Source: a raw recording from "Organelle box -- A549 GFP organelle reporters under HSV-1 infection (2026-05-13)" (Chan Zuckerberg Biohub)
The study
Live A549 human lung adenocarcinoma cells, each well carrying one GFP-tagged organelle marker, were left uninfected or given mCherry-tagged herpes simplex virus 1 (HSV-1) at MOI 3 and imaged on a spinning-disk confocal.

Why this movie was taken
It is one of 16 fields from infected well C2, with 8 uninfected control fields from well D2, in a collection pairing organelle reporters with label-free imaging. It was not chosen for what it shows and may be uneventful. Four panels show one field: top left, GFP-tagged MAP4 (microtubule marker), a maximum projection that may not span the cells' whole depth; top right, label-free phase reconstructed from brightfield, one plane; bottom left, the virus's mCherry, which fills infected cells, one plane; bottom right, Hoechst (DNA), one plane. There are 8 frames, at 0, 3, 6, 9, 12, 15, 18 and 21 h after virus was added; 0.352 µm per pixel. Cells can move, divide or detach unseen between frames. Fluorescence is shown at fixed contrast with gamma 0.7, and the brightest parts can saturate. Bleaching, drift and focus are uncorrected. Fields of one well may overlap and are not independent replicates.

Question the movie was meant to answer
Do the microtubule marker, cell shape, DNA stain and viral mCherry signal change over 21 h after virus is added, and if so, when and in which cells?

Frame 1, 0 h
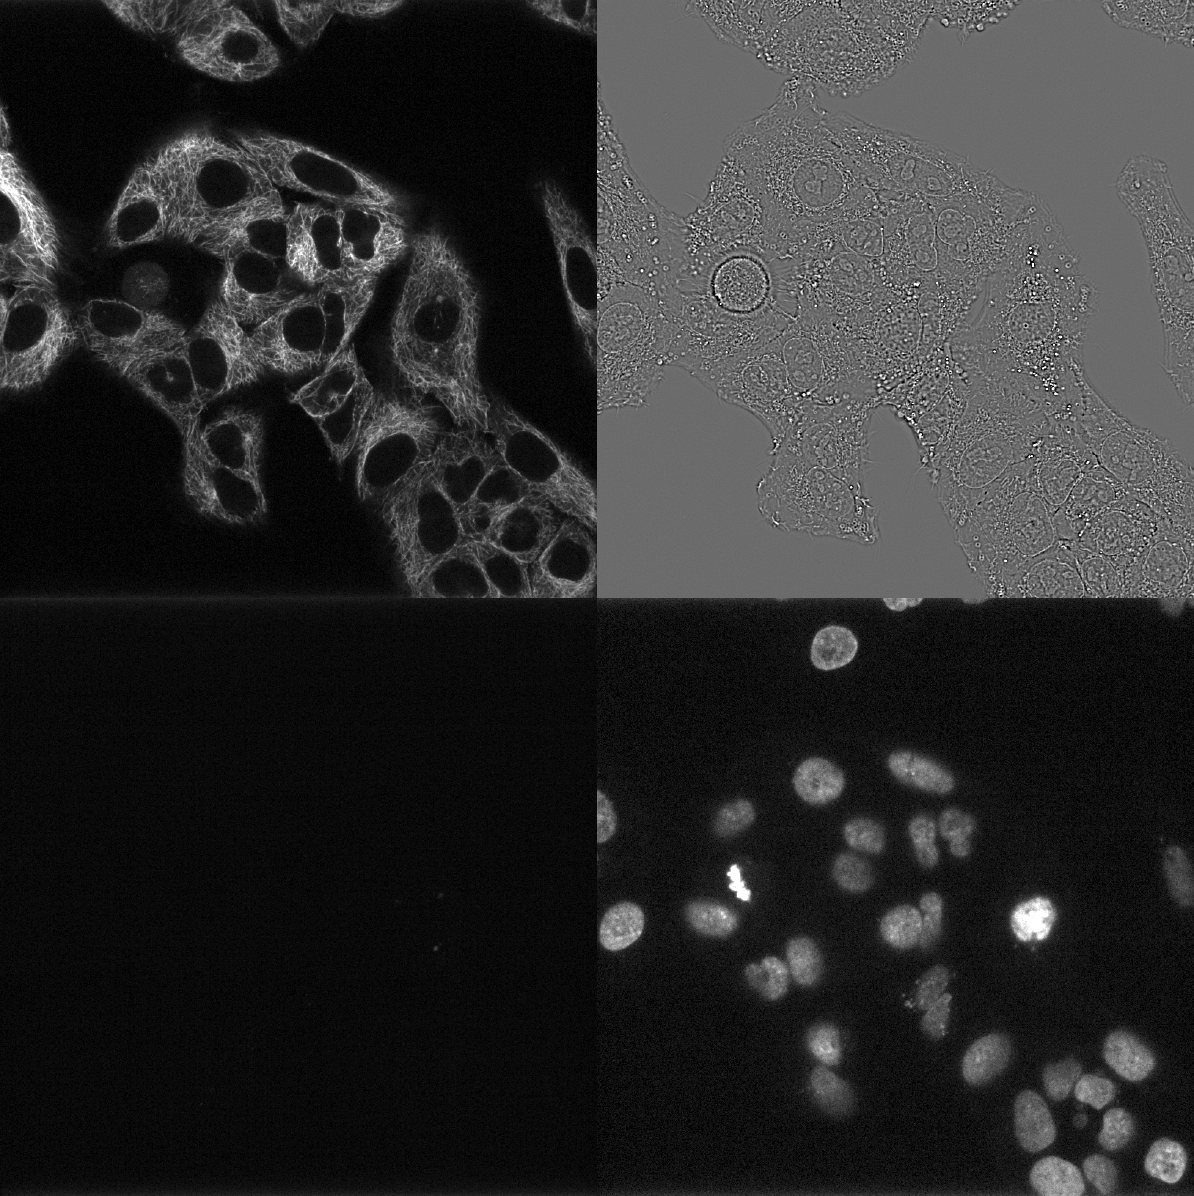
A549 cells, which derive from lung epithelium, are growing here as spread islands whose microtubules carry organelles and hold the flattened shape. MAP4 binds along these polymers and stabilises them, so GFP-MAP4 reports the lattice. From other work, HSV-1 fuses with the cell, its capsids ride dynein along microtubules to nuclear pores, and viral DNA replicates in the nucleus, often pushing host chromatin to the rim. The experiment asks when each cell makes viral mCherry and whether its microtubules, chromatin and adhesion then change.

At 0 h the cells look uninfected. Fine MAP4 filaments fill the cytoplasm and skirt the nuclei, phase shows thin cells with intact contacts, and most nuclei have evenly textured DNA, several of them lobed. No cell body has mCherry; the few faint specks lie over a granule-rich cell and are probably autofluorescent vesicles. Virus may already be bound, but expression needs hours.

The population is cycling. One rounded cell holds a compact chromosome plate, fitting metaphase, its MAP4 dim probably because it rises beyond the imaged depth. The granule-rich cell, still spread, has bright, clumped chromatin and MAP4 foci over its nucleus, suggesting prophase with centrosomes organising a spindle.

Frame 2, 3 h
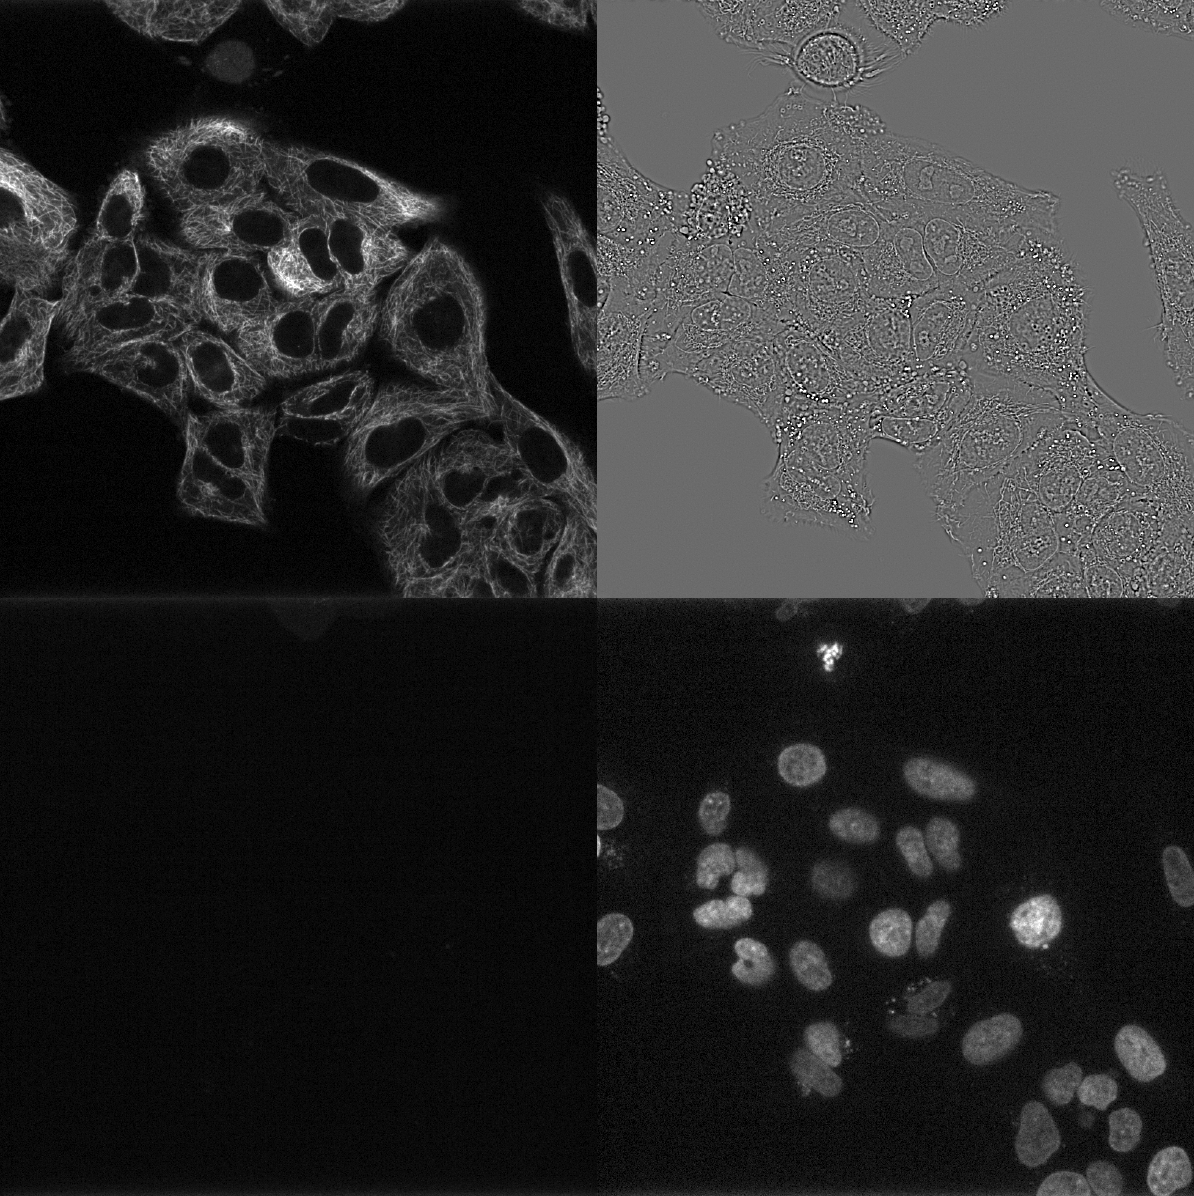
Two parts of the system are moving at once: the cells keep cycling, and viral expression is only just becoming detectable. A very faint mCherry haze now outlines one cell at the top edge and, barely, its neighbour, probably the first to make viral protein. All other cells lack it, which does not rule out early infection.

The earlier metaphase cell has apparently divided. Two closely paired nuclei lie near its former position, and spread cells with a rebuilt MAP4 lattice fill the gap. Above the island, a formerly flat cell has rounded onto retraction fibres with compacted chromosomes and dim MAP4, fitting early mitosis.

The granule-rich cell stays spread with an intact nucleus. Three hours is too long for prophase, so my earlier reading now looks doubtful; late G2 or a stalled cycle is possible.

One cell on the island's left side has pulled in to a narrow, coarse-surfaced body around a small nucleus. This could be early cytopathic change, stress or movement, and without mCherry I can't attribute it to virus. Elsewhere the microtubules remain filamentous.

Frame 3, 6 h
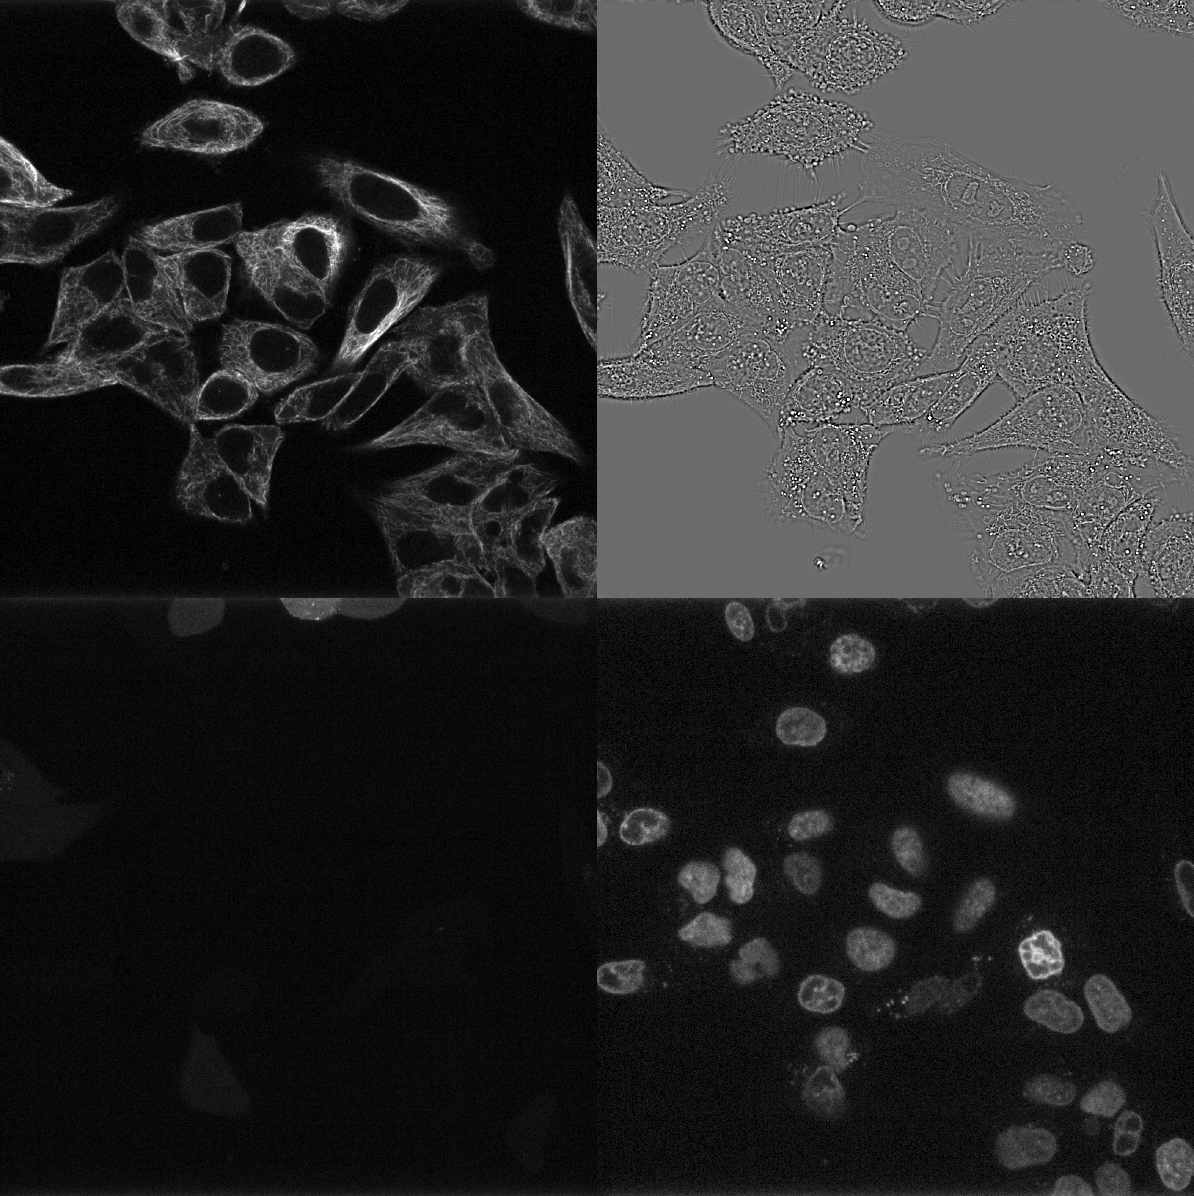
Infection is now reorganising nuclei, and the island is losing cohesion. mCherry fills cells at the top edge, two at the left edge and, more faintly, the lower cell of the pair below the island, so viral expression is starting asynchronously. Several nuclei now have chromatin at the rim or in strands around DNA-poor spaces, which fits viral replication compartments displacing host DNA. These nuclei lie in cells with clear mCherry or a haze just above background, while cells with no haze keep mostly even chromatin; nuclear change and first reporter therefore appear together at this time resolution.

The granule-rich cell's nucleus has this pattern too, with a trace of mCherry around it, further weakening my prophase reading, though its chromatin was already unusual at 0 h.

Many cells have narrowed, opening gaps bridged by thin fibres. MAP4 filaments persist, drawn alongside nuclei and cell edges, so retraction doesn't require microtubule loss. Weaker adhesion or higher contractility could drive it. mCherry-negative cells retract too, but uninfected cells in the control fields keep spreading over the same hours, which points to exposure to virus, perhaps infection too early for the reporter to show.

Where the mitotic cell rounded, a spread cell has one clumpy nucleus; I can't identify a sister.

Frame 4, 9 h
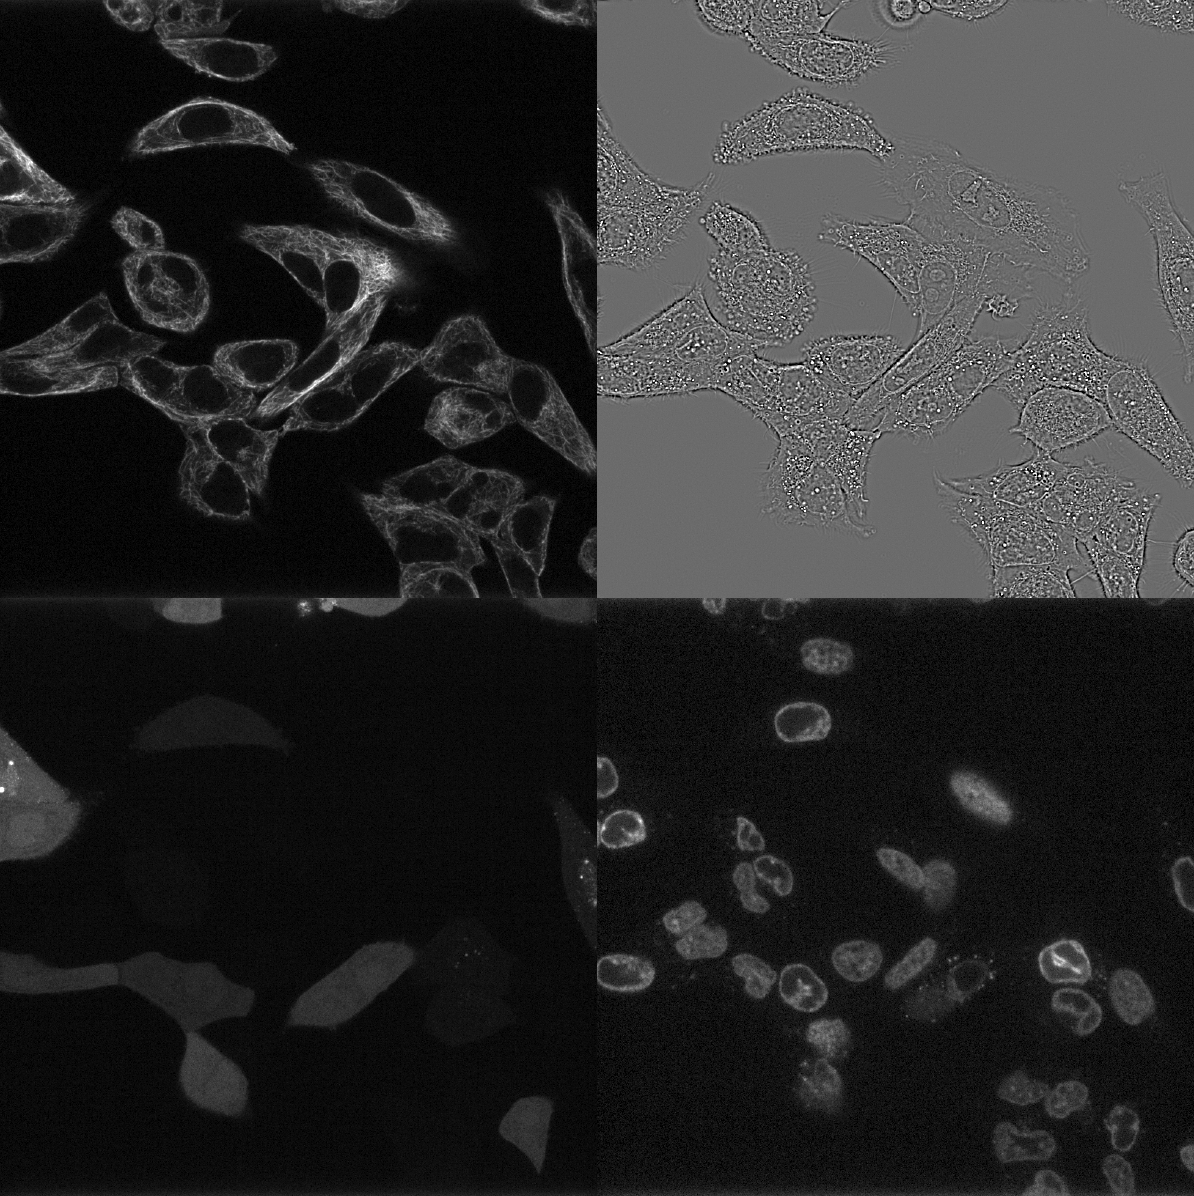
Viral expression is spreading through the island, and a few neighbouring cells have merged outlines that could mean fusion. mCherry has brightened in the left-edge cells and appeared in several more. At the island's centre, a narrow pair separated by a clear MAP4 border at 6 h now forms one outline with two nuclei and even mCherry; a neighbouring pair looks similar. On the left, two adjoining cells appear replaced by a rounded body with two curved nuclei around a central MAP4 mesh, its mCherry barely visible. HSV-1 glycoproteins can fuse membranes, but infected cells fuse only rarely unless the virus carries syncytial mutations (PMC5962101), so small syncytia are possible, with overlap or missed movement as the alternative.

The isolated upper cell turned from evenly textured chromatin to a rim as faint mCherry appeared, supporting the idea that nuclear remodelling accompanies early expression.

Microtubules persist, but in the bright central cells they are sparse and drawn to the margins. Nearby mCherry-negative cells keep dense filaments and mostly even chromatin, suggesting that infection, not general stress alone, contributes.

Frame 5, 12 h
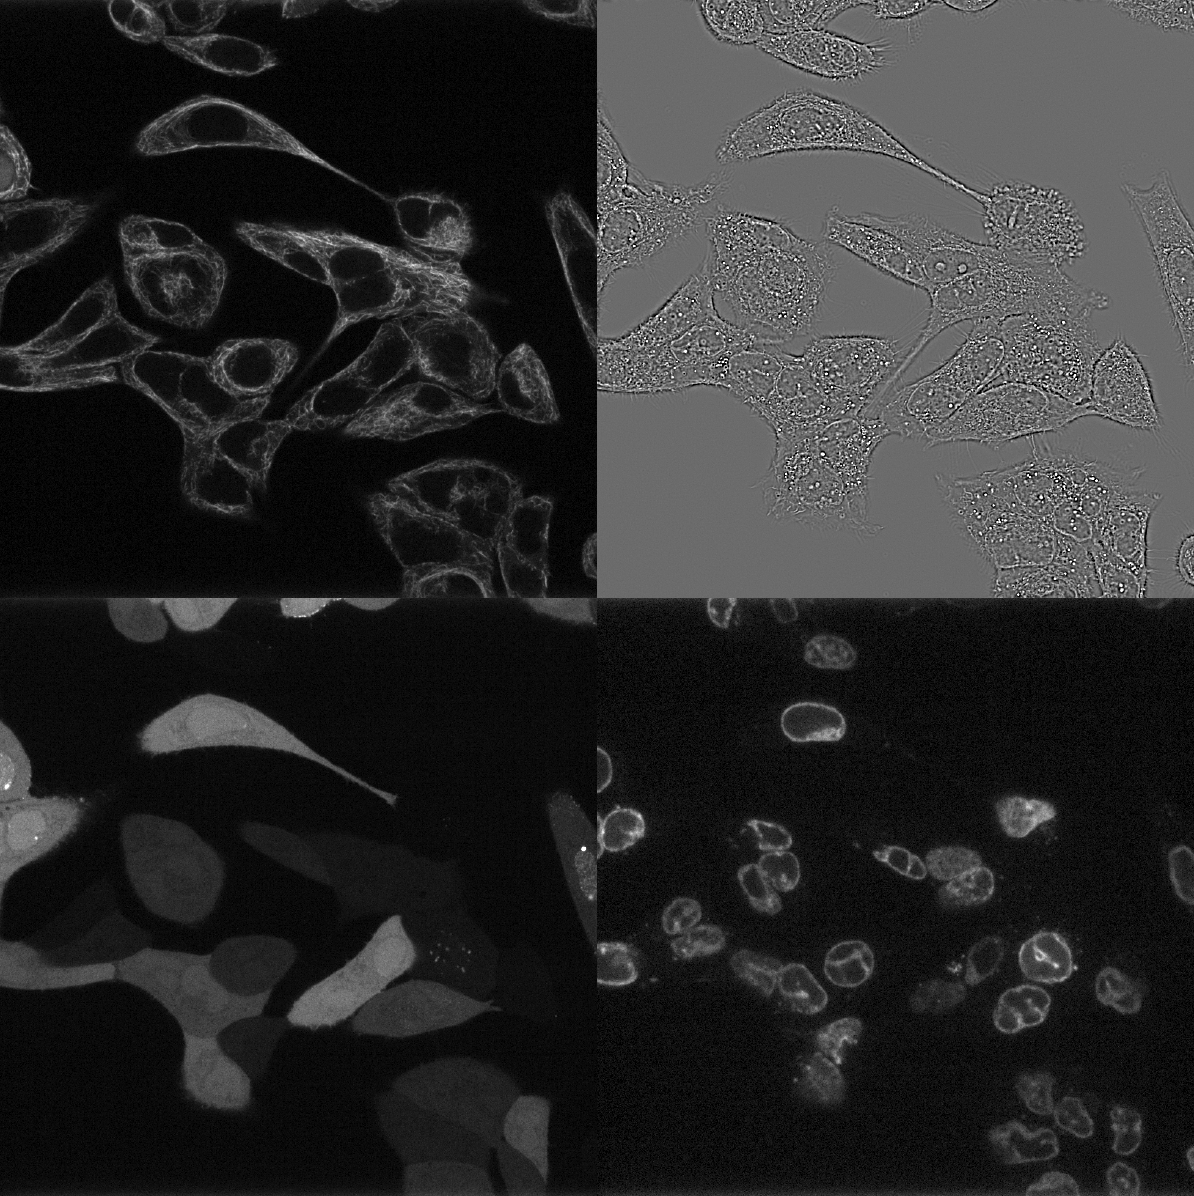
Viral expression has become nearly island-wide, and each cell sets its own level. The upper cell's mCherry rose sharply, about ninefold in linear signal, while its nucleus grew slightly and its chromatin collapsed to a thin rim with one residual clump, fitting expanding replication compartments. Central cells that had dense microtubules, mostly even chromatin and no mCherry now show faint mCherry, and one nucleus has split into DNA-poor lobes. They were probably late expressers. Sharp mCherry steps between touching cells, as in the body above the central gap, show that most cytoplasms remain separate.

In the lower-right cluster, two bordered cells now form one outline with two nuclei, even mCherry and a MAP4 mesh between them, so fusion is possible there. On the left, even mCherry covers the rounded body and its small neighbour, but MAP4 still arcs between them, and two cells that began expressing together would also match.

The granule-rich cell has little mCherry despite its remodelled nucleus, though its level is now clearly above background. The upper-right cell has contracted, its nucleus irregular, without clear mCherry; early infection or stress could explain this. MAP4 filaments persist, so even strong expression has not abolished the lattice.

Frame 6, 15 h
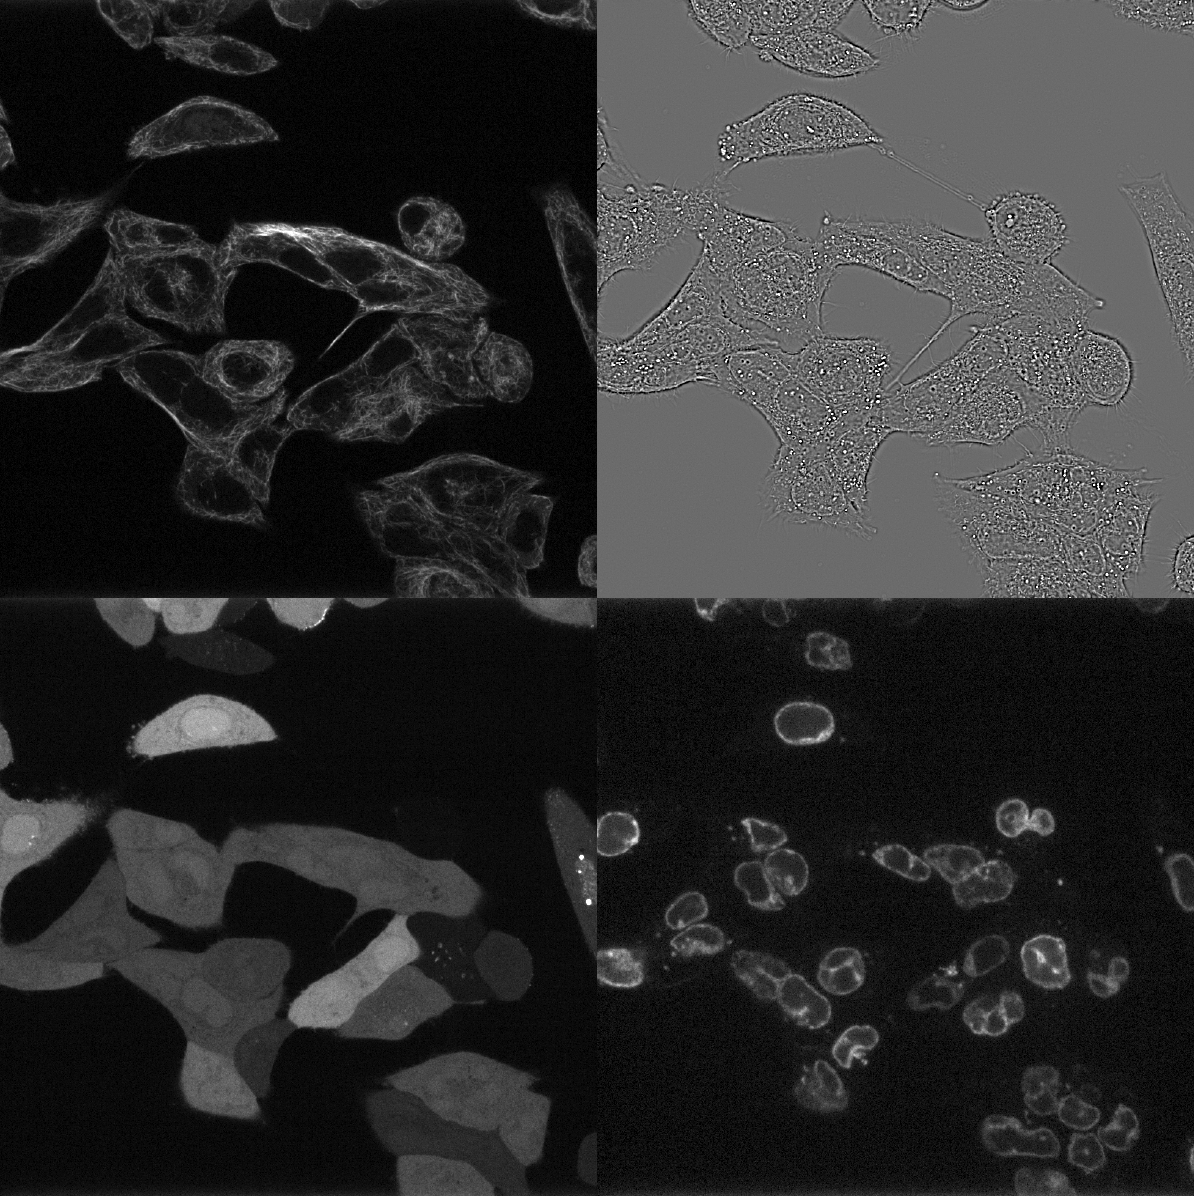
Infected cells keep making viral protein, and late starters are catching up with brighter neighbours. In the lower-right cluster, the right-hand cell held its mCherry level while the adjoining two-nucleus cell rose almost threefold, until both matched. Sharing one pool would have dimmed the brighter cell, so new synthesis explains this better than fusion. Above the central gap, both the left lobe and the larger dim part rose about four- to fivefold to similar levels, forming an evenly mCherry-filled outline with several nuclei and thick MAP4 bundles along its outer edge. This could be adjoining cells at matching levels or a syncytium; either way its microtubules were realigned, probably as it stretched.

The left rounded body has spread again and touches its neighbours, so rounding there was reversible.

The isolated upper cell withdrew its long tail, leaving a thin fibre, while its mCherry rose further and its last large chromatin clump disappeared. Its MAP4 lattice is dimmer but still filamentous.

The upper-right cell, still without clear mCherry, and the faintly positive cell at the island's right tip have rounded, with nuclei split into lobes. Dying or abnormal division could explain this. The granule-rich cell remains dim.

